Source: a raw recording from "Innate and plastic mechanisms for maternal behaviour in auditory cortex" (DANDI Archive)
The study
Mouse pups away from the nest emit ultrasonic distress calls, and virgin females can learn to retrieve them while co-housed with a mother and litter. The authors imaged calcium in excitatory or inhibitory neurons of female auditory cortex during tones, pup calls and tempo-morphed calls, to ask how much call sensitivity is innate and how experience and oxytocin shape it.

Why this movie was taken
It is one of many recordings, made to follow responses across co-housing. Mouse NV36 (C57BL/6 virgin female, co-housed, tested for retrieval every 12 h) is imaged in vivo 24 h after first retrieving. Pup calls with changed intervals between syllables were played; sound times are not stored. One grey two-photon panel shows a calcium indicator (type not recorded) in excitatory neurons; a cell brightens as calcium rises with firing. Excerpt: raw frames 556-789 of 820, about 0.26 s apart, 0-59.14 s on the clip clock. Three-frame running mean (0.8 s), slight smoothing, fixed contrast, enlarged 1.5-fold; brief events are blurred. Motion and bleaching are uncorrected, so shifts of the whole field can mimic brightness changes. Scale is not recorded; the picture may be rotated or mirrored. Not chosen for its content; it may be uneventful.

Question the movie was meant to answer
Do excitatory neurons change brightness while morphed calls are played, and if so which, when and for how long?

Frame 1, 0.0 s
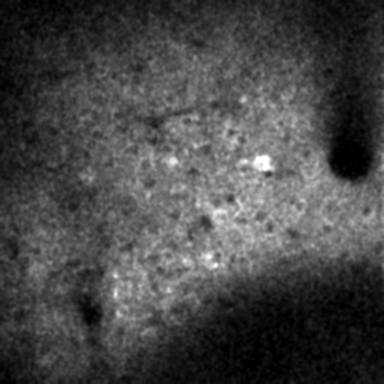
This is a sheet of auditory cortex in a living female mouse, where excitatory neurons carry a calcium indicator. When such a cell spikes, voltage-gated channels let calcium in, the indicator brightens within a fraction of a second, and the signal then fades over about a second or more as pumps clear the calcium. These neurons receive thalamic and recurrent cortical input, while local inhibitory cells, unlabelled here, restrain how many fire and for how long. Morphed calls test whether, a day after this female first retrieved a pup, her neurons respond only near the natural syllable rhythm or across a wider range of tempos.

The tissue looks mostly at rest. Dendrites and axons form a diffuse, grainy glow, and many cell bodies or their nuclei appear as small dark holes in it, some with faint rims, as expected if the indicator stays in the cytoplasm and resting calcium is low. Blood vessels probably cast the large round shadow, the thin dark line and perhaps the broad dark border. One compact soma is far brighter than its neighbours, and a few small spots near the dark border are moderately bright. A single frame cannot separate firing from heavy indicator expression or a calcium-loaded, unhealthy cell; only a rise and decay will.

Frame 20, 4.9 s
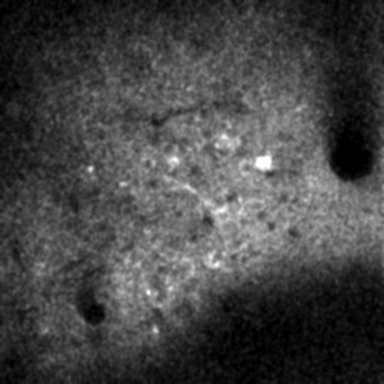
Several neurons fire at nearly the same time, and the brightest soma shows that it is active and not just heavily labelled. By 0.8 s it is brighter and fills out to the base of its processes, then shrinks back toward its starting level over about 4 s. The fast rise suits a burst of spikes; a fall this slow suits calcium clearance with some continued firing, though the cell stays bright at rest, perhaps from high expression. At 0.8 s a soma with a short process, on the far side of the thin vessel, and a compact spot beyond the small round vessel also brighten; both are falling by 1.5 s, and the spot has mostly faded by about 4 s. Shared input, from a call or from spontaneous network activity, could recruit these scattered cells while most, including the central ring-shaped soma, stay quiet.

At 4.9 s a different set appears: a small group of somata beside the bright cell and a long, thin neurite pointing toward the central ring, probably a dendrite invaded by back-propagating spikes or firing locally. A slight focus shift could also have helped reveal it.

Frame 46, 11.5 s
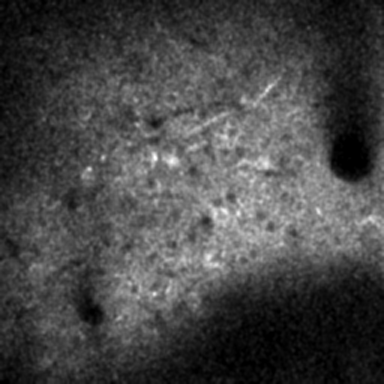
Activity passes between cells rather than engaging the whole sheet. The brightest soma loses most of its signal by 8.2 s, when a ring with a darker centre shows, and is faint at 10.5 s. Its starting brightness was therefore not a fixed resting level, as I suggested; probably calcium was already raised at 0 s, though a small focus shift could add to the drop. The nearby group of somata also fades as calcium clears.

Meanwhile, a soma on the far side of the tissue brightens by 8.2 s and dims over the next few seconds, and a central ring-shaped soma stays visible from 5.9 s.

Different neurites light up briefly: the earlier one is gone by 5.9 s, a curved one appears only at 7.2 s, and straight segments near the thin vessel appear at 11.5 s. They are probably separate dendrites or axons carrying spikes. At 11.5 s a spot beside a steady soma also brightens. Without sound times, calls and spontaneous activity remain equally possible causes.

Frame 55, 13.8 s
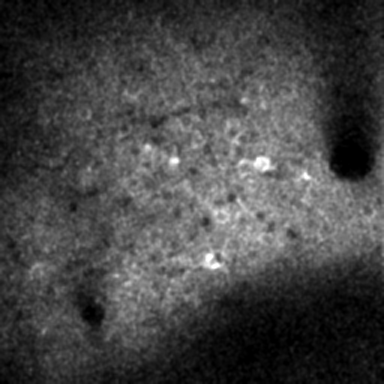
Excitatory neurons fire in a staggered sequence rather than all together. A soma between the steady compact cell and the thin vessel leads, lighting up from 12.0 s, peaking at 12.5 s and losing about half its signal by 13.8 s. A cell next to the large vessel shadow follows within about half a second: its soma and a short process are very bright by 12.8-13.1 s, then shrink to a small spot by 13.8 s. Both probably fired brief bursts and are clearing the calcium. A cell beside the broad dark border builds more slowly from 12.8 s, as if spikes added calcium faster than it was cleared. The soma that was brightest at the start, dim since about 10 s, lights up abruptly between 13.6 and 13.8 s. Such different timing in one field favours separate firing over a shared brightness artefact, and could reflect differing responses to a call or ongoing activity.

The straight neurites near the thin vessel and the spot beside the compact soma fade within about 1 s, while the dark gaps and the vessel hold their places. A brief calcium rise in dendrites or axons therefore fits better than a change of focus.

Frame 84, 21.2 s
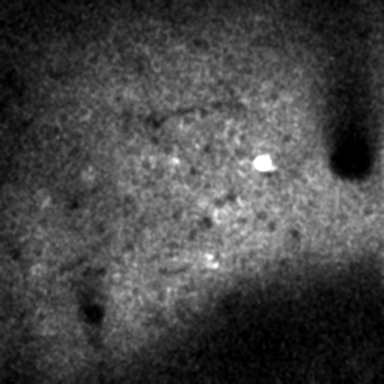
One excitatory neuron fires repeatedly while most of its neighbours stay quiet. The soma between the large vessel shadow and the tissue centre, the cell that was brightest at the start, dims from about 14.5 to 16.4 s, brightens again to a second peak at 17.4 s and is faint by 20.0 s. By 21.2 s it is brighter than at any point since 13.8 s, suggesting a stronger burst or several closely spaced ones. Its neighbours and the vessels barely change, so a field-wide shift is unlikely. The rises begin about 3 and then 4 s apart, which could reflect repeated calls, but too few are seen to establish a rhythm, and spontaneous bursting fits too.

The cell by the vessel shadow is nearly gone by 15.1 s, while the one at the dark border peaks near 14.5 s and fades more slowly to two persistent spots, consistent with calcium clearance. At 15.1 s a thin neurite directed toward the central ring-shaped soma lights up for under a second, along the same path that lit at 4.9 s, with the nearby dark gaps unchanged. It is probably one dendrite or axon active twice, though its parent cell is uncertain. The ring itself stays steady.

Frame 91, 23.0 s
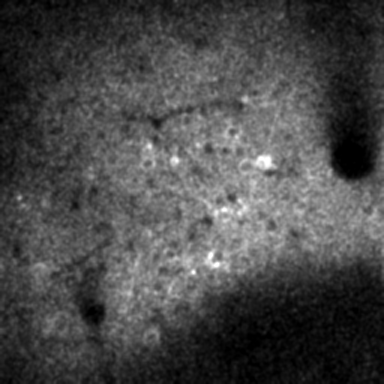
The cortex begins a field-wide rise in activity. From about 22.3 s the diffuse glow between cell bodies brightens across the whole sheet, by roughly a tenth of its displayed level by 23.0 s. In other cortex, two-photon signal from this neuropil reflects the summed calcium of many axons and dendrites (PMC5519560), so many inputs and processes are probably active together. The dark gaps brighten as well but keep their places, and the pattern of nuclei and vessels stays well matched to earlier seconds, so a slight depth wobble might alter single rims without explaining the broad rise. Changes in blood absorption can also mimic activity, but the example measured with an inert label at running onset was only about 1% (PMC12119086).

Individual cells join. The soma between the steady compact cell and the thin vessel brightens again by 23.0 s, a small spot near the tissue edge appears, and a faint ring emerges between the small round vessel and the dark border. The once-brightest soma runs the other way: it stays intense to about 22.0 s, then dims and shows a dark nucleus by 22.5 s, as expected when calcium in it is being cleared. Shared drive from a call, or a spontaneous change of network state, could produce the broad rise.

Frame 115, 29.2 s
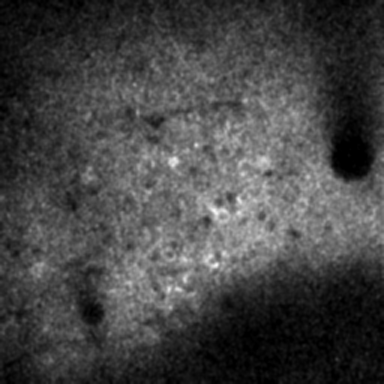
The field-wide rise peaks, and one excitatory neuron fires twice while the previously brightest one quiets. The neuropil is brightest at about 23.6 s and is back to its usual level by 25 s. As it peaks, the soma between the small round vessel shadow and the broad dark border goes from a faint ring at 23.0 s to brightly filled by 23.8 s, dims over the next 2 s, brightens again at 26.6-27.1 s and is weak by 29.2 s. These are probably two bursts about 3 s apart, each followed by calcium clearance. Neither is wholly private. A soma at the tissue edge beyond the thin vessel rises slightly at 23.6 s and clearly at 25.9 s, and at about 27 s the cell at the dark border, one tissue-edge cell and the neuropil show small rises. Shared input, from repeated calls or from spontaneous network events, is therefore likely.

The once-brightest soma fades gradually to a weak rim by 29.2 s, while the compact soma closer to the thin vessel stays bright. This favours falling calcium, probably with little new firing to replenish it.

A spot between the compact and once-brightest somata flashes at 28.2 s, and short bright segments appear near the dark border by 29.2 s; both may be neurites.

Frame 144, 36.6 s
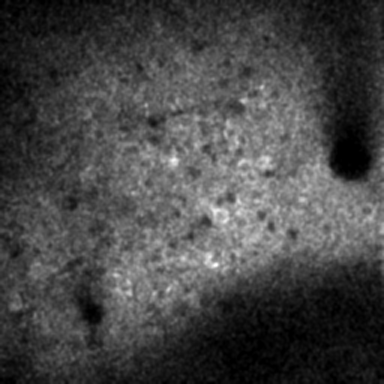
The sheet enters a quieter stretch in which single neurons fire in turn. The soma at the tissue edge beyond the thin vessel goes first, bright from 31.0 to 32.3 s and fading by 33.3 s, and a ring-shaped soma above the small round vessel rises briefly at 31.0-31.5 s. The neuron between the steady compact soma and the thin vessel is not distinguishable at 31.7 s, appears at 32.8 s, is brightest at 34.1 s and has nearly faded by 35.3 s. It is probably the cell that led the sequence at 12.5 s, so it can be recruited again after a long pause. The compact soma beside it barely changes, so short bursts followed by calcium clearance are more likely than a focus shift. Near 36.3 s a weak soma appears at the tissue edge beyond the small vessel. A call or spontaneous input could have driven any of these.

The formerly brightest soma stays weak and by 36.6 s is a rim around a darker centre, next to a similar ring. It has probably returned near resting calcium. The central ring-shaped soma remains steady, so its brightness more likely reflects indicator level than ongoing bursts.

The segments by the dark border are largely gone by 30.5 s. A brief tissue displacement near 30 s may contribute to that loss, but by 36.6 s the nuclei and vessels match their usual pattern.

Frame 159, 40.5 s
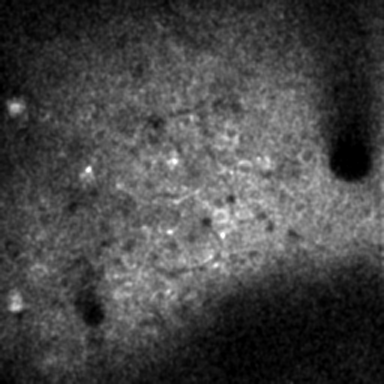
The quiet stretch ends as two widely separated excitatory neurons fire almost together, with a third following. Both lie at the edge of the tissue opposite the large vessel shadow, one of them beyond the small round vessel. They are faint at most at 38.4 s and bright by 39.2 s, and the one beyond the small vessel has clearly dimmed by 40.5 s, as expected when calcium is cleared after a burst. That cell was already a weak soma at 36.6 s and had faded again before this larger rise, so focus alone is unlikely to explain it. Such coincident firing suggests shared input, from a call or a spontaneous network event. A third soma, between this pair and the steady compact cell, is a faint patch until 39.9 s and strongly bright by 40.5 s, so it was recruited later or by different input. It is the far-side cell that fired near 8.4 s.

The neurites near the thin vessel at 39.2 s follow the same lines as those seen at 11.5 s, and the spot beside the compact soma returns with them, so the same processes are probably active again. Long curved neurites nearer the centre light at 40.5 s and may also carry spikes. The tissue is briefly displaced near 38.4 s but has settled by 39.2 s, so motion explains little of this.

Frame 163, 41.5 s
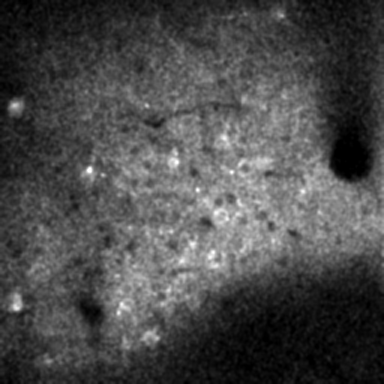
A second field-wide rise begins. Between 41.0 and 41.5 s the neuropil glow brightens across the sheet by about 5%, most strongly near the dark border, while the nuclei and vessels keep their arrangement. As near 23 s, summed calcium in many axons and dendrites is a better explanation than a new depth, although a small wobble may sharpen some rims. The long curved neurites seen at 40.5 s fade by 41.0 s, before the broad rise, as expected for a brief calcium signal being cleared.

The three recently active neurons keep raised calcium: the pair at the tissue edge and the later-recruited soma stay bright, so clearance is not complete.

Several other cells switch on together between 41.2 and 41.5 s. A rimmed soma and a broader one brighten between the small round vessel and the dark border, and the soma at the tissue edge beyond the thin vessel lights up as well. The broader one lies where the twice-firing cell was and is probably firing again. That the same two cells were also active during the earlier field-wide rise suggests they share its drive, whether from a call or from network state; a decay is not yet seen.

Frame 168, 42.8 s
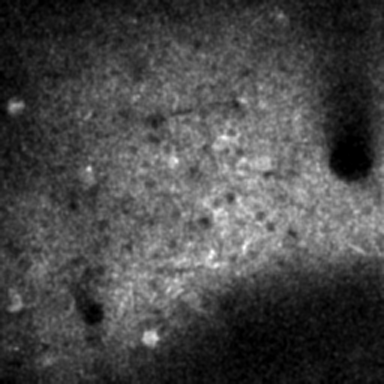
The field-wide rise peaks at about 41.7 s and subsides, and several excitatory neurons fire with it. The broader soma between the small round vessel and the dark border goes from a patchy, modest signal at 41.5 s to a brightly filled cell by 41.7-42.0 s, peaks at about 42.2 s and is dimming by 42.8 s. This supports the rise suspected earlier and shows that the cell that fired twice near 24-27 s can be recruited again after a long pause. The rimmed soma closer to the vessel peaks at 41.7-42.0 s and loses more than half its signal by 42.8 s, and the edge soma beyond the thin vessel peaks and falls alongside it. Such rises and graded falls suit short bursts followed by calcium clearance. Shared input probably recruited the three together, from a call or from a spontaneous change of network state.

The later-recruited soma and the edge cell beyond the small vessel dim, consistent with clearance, while the other edge cell loses less. Short neurite segments near the dark border light at about 42.0-42.3 s and weaken by 42.8 s, probably dendrites or axons active in the same event. The central ring and thin vessel soften slightly, but nuclei and dark gaps hold their places, so depth change can account for only a little of this.

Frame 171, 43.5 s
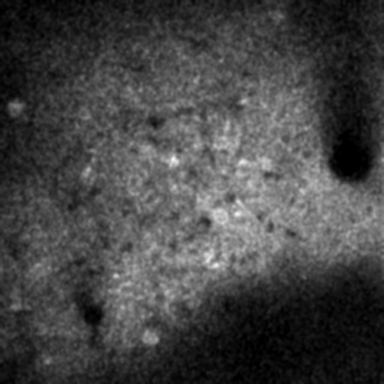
The recently active neurons are clearing their calcium as the field-wide rise ends. The soma between the small round vessel and the dark border was still brightly filled at 42.8 s and dims step by step to a clearly weaker disc by 43.5 s, keeping its outline; this continued fall supports a real burst. The rimmed soma near the vessel is nearly back in the background by 43.3 s, and the neuropil glow returns to its usual level. Both edge cells also dim, the one beyond the small vessel to little more than a thin streak, while the steady compact soma holds its brightness. Different rates of loss in one field fit separate clearance in each cell better than a common optical change.

The short neurites near the dark border vanish by 43.3 s, as expected for brief signals. A straight neurite and a spot appear beside the central ring-shaped soma, which looks sharper. A slight change of depth may contribute to these, so they need not carry spikes. No soma shows a convincing new burst.

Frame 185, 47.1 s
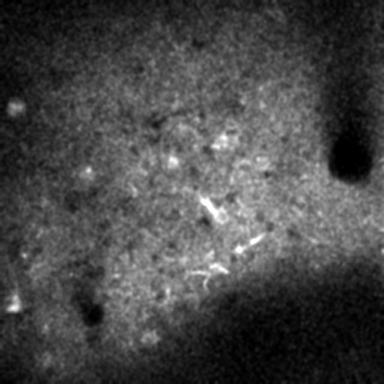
Excitatory neurons fire in sequence, and then several neurites light up together. The cell at the dark border leads, flaring at 44.0 s and falling by 45.3 s, a short burst followed by calcium clearance. The soma between the tissue edge and the steady compact cell, the one recruited late near 40.5 s, is bright by 44.8 s and declines from 45.8 s. The edge cell beyond the small vessel climbs from 44.5 s to a peak at 46.1 s and is still well raised at 47.1 s, so it fires again about 6 s after its earlier burst. The other edge cell also turns upward from about 45 s, but more slowly, and is still rising at 47.1 s. These different time courses argue against one focus artefact.

By 47.1 s a thick process touching the central ring-shaped soma becomes intense, along with branched segments near the dark border. The process was already faintly visible at 46.6 s, so calcium probably rose within it, through back-propagating spikes or a local dendritic event. The far stretch of the thin neurite that pointed toward the ring at 4.9 and 15.1 s stays dark, so this is probably a different process. The ring itself barely brightens, so the process may belong to another cell. A call remains an unproven trigger.

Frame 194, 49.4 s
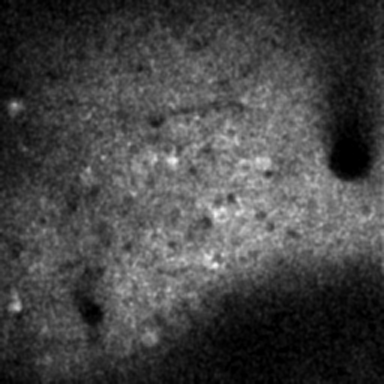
The neurites lose their signal within about 1.5 s, as expected when a brief calcium rise is cleared, while the second edge cell completes its own burst. The thick process touching the central ring dims and narrows to a thin strand by 48.6 s and is gone by 49.2 s, while the ring persists. That graded loss suits calcium clearance in a dendrite, but does not show that the dendrite belongs to the ring-shaped cell.

As the branches near the dark border weaken, a separate beaded neurite beside the small round vessel appears at 47.4-47.6 s, peaks at 47.9 s and is mostly lost by 48.6 s. It may carry its own spikes. Successive exposure by tissue movement is a weaker explanation, because the nuclei and dark gaps keep their arrangement.

The edge cell farther from the small vessel reaches its second peak at 47.9 s, nearly 2 s after its partner, and both are falling by 49.4 s. Their second activation is therefore staggered, where the first was almost simultaneous. The soma between the small vessel and the dark border shows two weak rises, at 47.4 and 49.2 s. A patchy soma between the thin vessel and the ring fades from about 47.5 s, and the later-recruited soma weakens, while the compact soma stays bright.

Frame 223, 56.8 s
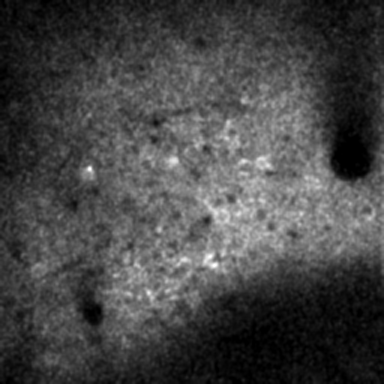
One excitatory neuron fires again after a long silence, and another follows about 2 s later. The first lies between the large vessel shadow and the tissue centre and is the cell that dominated the early record. It is a weak ring until 53.3 s, intense at 54.0-54.3 s and much dimmer by 55.6 s, while the ring beside it hardly changes. That fits a short burst followed by calcium clearance, so its quiet since about 29 s was a pause and not the end of its firing. The soma between the tissue edge and the compact cell is faint through 55.6 s and bright at 56.8 s. It was strongly active near 8.4, 40.9 and 45.1 s, so this is its fourth clear rise, though no decay is yet seen.

Before this, both edge cells fade into the background by about 52 s, the one beyond the small vessel later and with a small extra rise near 50.7 s, consistent with calcium clearance. By 56.8 s bright segments near the dark border include the beaded neurite that lit at 47.9 s, so the same process is probably active again. Calls or spontaneous input could drive either soma.

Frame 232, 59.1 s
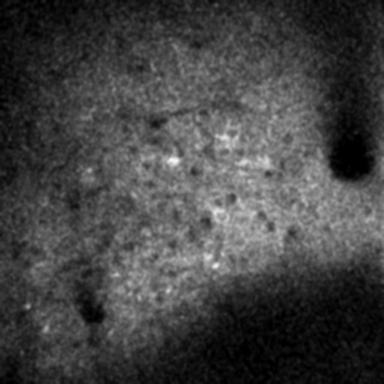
The neuron between the tissue edge and the compact soma now clears its calcium, supplying the decay that was missing at 56.8 s. Its soma dims from 57.3 s and is a weak patch by 58.4 s, while the compact soma stays bright, so a fourth short burst is likely.

A short neurite between the small round vessel and the dark border is brightest at 57.3 s, is still visible at 57.6 s and is nearly gone by 58.4 s. It lies where the beaded neurite lit near 47.9 s and rises and falls over a similar time, while the dark gaps around it stay put. That favours a repeated dendritic or axonal calcium rise in one process, though a small depth wobble cannot be excluded. Small spots beside the thin vessel and the compact soma appear at 58.4 s, where similar spots appeared near 36.1 s and again near 41.7 s; they may be parts of another neurite crossing the plane.

Excitatory firing therefore ends this excerpt as it ran for most of it: sparse, staggered and usually lasting a few seconds per burst. Without sound times, it cannot be assigned to calls or to any preferred tempo.

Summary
Excitatory neurons of auditory cortex signal by spiking; each burst lets calcium in, and pumps then clear it over seconds, while inhibition that is not visible here probably helps keep the active set small. In this female, firing was mostly sparse and staggered. One soma between the large vessel shadow and the tissue centre dominated early, with its largest signal at about 0.5-1 s, slow decay to 10 s, and renewed bursts near 14, 17 and 21-22 s. It then stayed weak from about 29 s until a short burst at 54.0-54.3 s. Other cells took turns: one between the compact cell and the thin vessel at 12.5 and 34 s, one beside the vessel shadow at 13 s, one between the small vessel and the dark border at 23.8, 27 and 42.2 s, and two edge cells almost together at 39.2 s. The soma between the edge and the steady compact cell rose near 8.4, 40.9, 45.1 and 56.8 s. Neurites lit briefly, most strongly at 47.1 s, and some lit again along the same path. Twice, near 23.6 and 41.7 s, the neuropil brightened across the whole sheet for about 2 s as several somata fired. The nuclei and vessels kept their arrangement, so depth shifts were small. By 59.1 s most somata were near rest.

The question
The movie answers this partly. Several excitatory neurons change brightness while most stay quiet. Single bursts last roughly 1-4 s, but repeated or prolonged firing keeps the dominant soma raised for about 9 s at the start and the edge pair for about 13 s. The dominant soma is intense at 21.2 s but only a weak patch at 40.5 and 59.1 s. The edge pair and the late-recruited soma are bright at 40.5 s and dimmer at 43.5 s, when the neuron near the dark border is a fading disc. Different cells peaking at different times, among stable neighbours, argues against a purely optical cause. Which neurons respond to morphed calls, and to which tempo, is not answered, because sound times are missing and spontaneous firing fits equally well. The 0.8 s averaging and any slight depth wobble make exact durations uncertain.

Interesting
1. Two field-wide neuropil rises, near 23.6 and 41.7 s, each come with firing of the neuron near the small vessel and of a soma at the tissue edge beyond the thin vessel. Neuropil signal reflects summed axons and dendrites (PMC5519560), so this may be a shared input volley or a change of brain state; changes in blood absorption are possible but the example measured at running onset was only about 1% (PMC12119086). A pup-naive female hearing morphed calls also shows field-wide rises at least as large, in a recording that moves more, so they need not depend on retrieval experience. Align them to sound times, pupil and running.

2. The dominant neuron is repeatedly active until about 22 s, stays weak for about 25 s, then bursts once. This could reflect adaptation, a change of tempo or a change of brain state. The pause is fairly certain, its cause unknown.

3. Two distant edge neurons rise together at 39.2 s and both rise again, but staggered: the one beyond the small vessel peaks at 46.1 s, the other at 47.9 s. They may share only some inputs. Measure their correlations over many trials, with and without sound.

4. A thick process beside the central ring-shaped soma lights up at 47.1 s while the ring barely changes. It could be a dendrite of a cell outside the plane or a local dendritic event. Confidence is moderate that calcium rose, low for its origin. Fast volumetric imaging with a second, calcium-insensitive label would trace the parent cell and separate calcium from movement.

